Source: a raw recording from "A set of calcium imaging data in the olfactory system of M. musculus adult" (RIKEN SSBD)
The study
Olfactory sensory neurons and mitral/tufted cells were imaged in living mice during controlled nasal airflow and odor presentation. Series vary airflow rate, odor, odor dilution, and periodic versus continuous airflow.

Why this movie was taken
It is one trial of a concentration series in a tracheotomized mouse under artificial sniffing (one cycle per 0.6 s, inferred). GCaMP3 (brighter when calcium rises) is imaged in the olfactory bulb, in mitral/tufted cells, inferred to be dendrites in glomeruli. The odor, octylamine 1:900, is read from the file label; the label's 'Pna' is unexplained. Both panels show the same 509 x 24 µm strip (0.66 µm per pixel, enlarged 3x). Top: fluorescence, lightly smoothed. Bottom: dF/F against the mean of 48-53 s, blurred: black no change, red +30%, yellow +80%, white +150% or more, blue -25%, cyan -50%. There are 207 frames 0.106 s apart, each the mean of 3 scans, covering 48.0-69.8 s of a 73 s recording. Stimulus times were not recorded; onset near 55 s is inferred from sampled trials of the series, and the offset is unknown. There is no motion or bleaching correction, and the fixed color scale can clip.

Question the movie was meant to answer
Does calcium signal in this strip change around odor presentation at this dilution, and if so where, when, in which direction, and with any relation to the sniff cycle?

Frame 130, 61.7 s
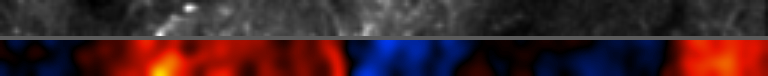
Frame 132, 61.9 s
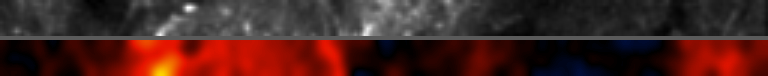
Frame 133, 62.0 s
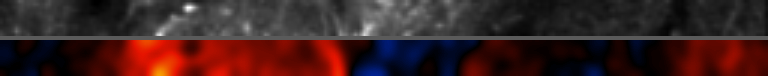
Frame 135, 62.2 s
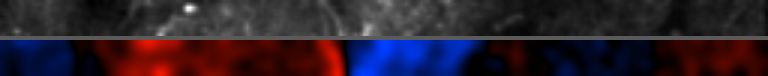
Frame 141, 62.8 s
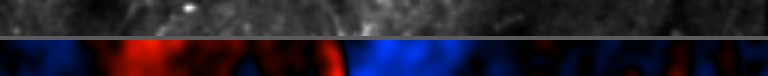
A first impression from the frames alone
The late depression lowers the patch's mean but spares its sniff pulse, as a change in optical baseline or tonic calcium would. Seen: near 62-63 s the patch swings between about +2% and -16%. Before odor it swung between about +7-11% and -9-12%. The mean falls about 6%, but the peak-to-trough size stays near 18%, and the mean recovers by about 65 s. Inference: weaker airflow-driven glutamate input should shrink the pulse as well as the mean. A roughly 6% multiplicative dimming predicts peaks near +2-4% and troughs near -15%, close to what is seen. Candidates are dilation of an overlying vessel absorbing light (functional hyperemia is known to lag odor-evoked bulb activity by about a second or more), a slow focus change, or a tonic calcium drop that leaves phasic input intact. The notes favored weaker sensory input, so this changes the reading.

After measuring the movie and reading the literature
The dimmed glomerulus pulses early, not unchanged
In one patch of one mouse recording, brightness sank about 5% around the end of an odor while the sniff-by-sniff pulse kept nearly its size but came early (clearly so in 3 of the 5 sniffs checked), so even dimming by something in the light path cannot be the whole story.

Three tests this claim needs could not be run: a calcium-insensitive reference, a repeat trial, and the airflow record. Everything below is one patch in one trial.

The patch, probably a mitral/tufted glomerulus, pulses with each artificial sniff before odor. The first reader saw its mean fall about 6% late while the pulse stayed near 18%, and proposed optical dimming or a tonic calcium drop that leaves the pulse alone. The numbers hold: mean -0.6% to -5.7%, swing 20.2 to 19.5. In the patch's fine structure, where haze cancels, the mean falls to 81% while the pulse falls only about 5%. That supports the reader's contrast between mean and pulse.

But the pulse is not unchanged. In 5 of 5 late cycles its phase is below all 11 pre-odor cycles. Two of six post-odor cycles are too, so only 3 of 5 are clearly outside control, up to about frame 147. The fitted advance is 70 ms in odor, 30 ms late and 0 ms afterwards. Loss is about 6% around the peak and fall, and near zero on part of the rise.

Uniform dimming predicts the same fractional loss at every phase and no timing change, so it fails as sole cause; so does a constant offset (RSS 149 and 158 against 39). A smaller optical or focus contribution remains possible: patch contrast drops and recovers only to 91-94%, although a bright punctum does not dim. Vessel width could not be measured.

The best account (about 70%) is neural: tonic calcium falls and the pulse is retimed. The mechanism is untested. Against patch-specific control, 5 of 6 pulsing regions nominally advance late and one does not, so a shared shift in odor or airflow timing is about 10% likely. Neighbour mixing plus scaling can fit the late windows with many terms, but it overfits controls and fails in odor, and the haze-free signal keeps the advance.

Could processing have made this? Each frame averages three scans over 0.106 s, which shrinks pulses alike in all windows and cannot advance them in one. The 30 ms estimate is below one frame and rests on fitting many cycles. Blur can mix neighbours. The excerpt includes recovery, but the late window overlaps odor offset, and changing phase within it slightly lowers fitted amplitude. The two panels derive from the same data, so their agreement is not replication.

The nearest opened work is PMC7378796, on sniff-locking and odor-evoked mitral phase shift; suppression in M/T glomeruli is also known. What is left is early pulses during a lowered mean around odor end. The probable source was not read.

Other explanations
1) Uniform optical dimming alone: about 5%. Predicts equal fractional loss at all phases, unchanged timing and a pulse falling with the mean; all fail. A partial optical contribution beside a neural change: about 15%; not excluded.
2) Tonic calcium drop with a wholly unchanged pulse: about 5%. Amplitude agrees, timing does not (offset RSS 158 against 39). The tonic part is kept in the best explanation.
3) Focus change: about 5% alone, 10-15% as contributor. For: patch contrast falls and returns only to 91-94%, and 0.2-0.3 px drift persists. Against: punctum not dimmed, mean recovers, timing changes.
4) Weaker sensory input shrinking mean and pulse together: about 10%. Whole-patch gain (0.94) and mean (0.95) match it; the fine structure (mean 81%, pulse about 95%) goes against it.
5) Shift in airflow or odor arrival timing: about 10% for the advance. For: 5 of 6 regions nominally advance. Against: 560-655 stays at 138-144° late, but with an error of 5-10°. No flow trace. It would not explain the dimming.
6) Bleed-through from neighbours plus scaling: about 5%. Went against me: scaling plus all six neighbour traces reaches RSS 47.7 in 131-153 and 6.3 in 142-162 (shift model 39.3 and 15.4), but with many more terms, and it also beats the shift model in the control window (1.4 against 8.3), so it overfits. In odor it fails (257 against 72). The best single fits use the distant right glomerulus or a negative far-left weight, which is not bleed. The haze-free signal keeps the advance.

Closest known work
Nearest opened: PMC7378796 (passages read), sniff-locking in OB neurons with GCaMP and patch recordings; a section on odor-evoked phase shift in putative mitral cells, citing mitral phase advance during excitatory responses. Same: odor advances sniff-locked timing. Differs: here a glomerular patch signal, with the advance seen alongside a lowered mean around odor end. That combination is what is left as new, in one patch and one trial.
PMC8059884 (passages read): M/T calcium suppression nearly always accompanies glutamate suppression. Same: suppression; differs: the passages read do not measure pulse timing in it.
PMC6597857 (passages read): artificial inhalation; phasic suppression, also to clean air; single cells.
PMC11908152 (passages read): M/T glomerular suppression grows with excitation elsewhere; awake, no sniff phase in passages read.
PMC13116878: airflow-driven basal activity. PMC6306510: sniff modulation mainly peripheral. Passages read in both.
Iwata 2017: not opened.

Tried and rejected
First palette inversion left residuals; replaced with the file's own palette, checked against grey dF/F, r=0.998. Raw peaks and troughs rejected (5.65 frames per cycle alias them). Dark-band width as a vessel readout was confounded by neighbours, so vessel dilation itself was not measured. A check crashed; rerun as a check. My earlier claim of a 3 s persistent advance is narrowed to about 1.5-2 s, and my claim that the reader's argument against weaker input fails is withdrawn for the fine structure. Source-paper searches failed.

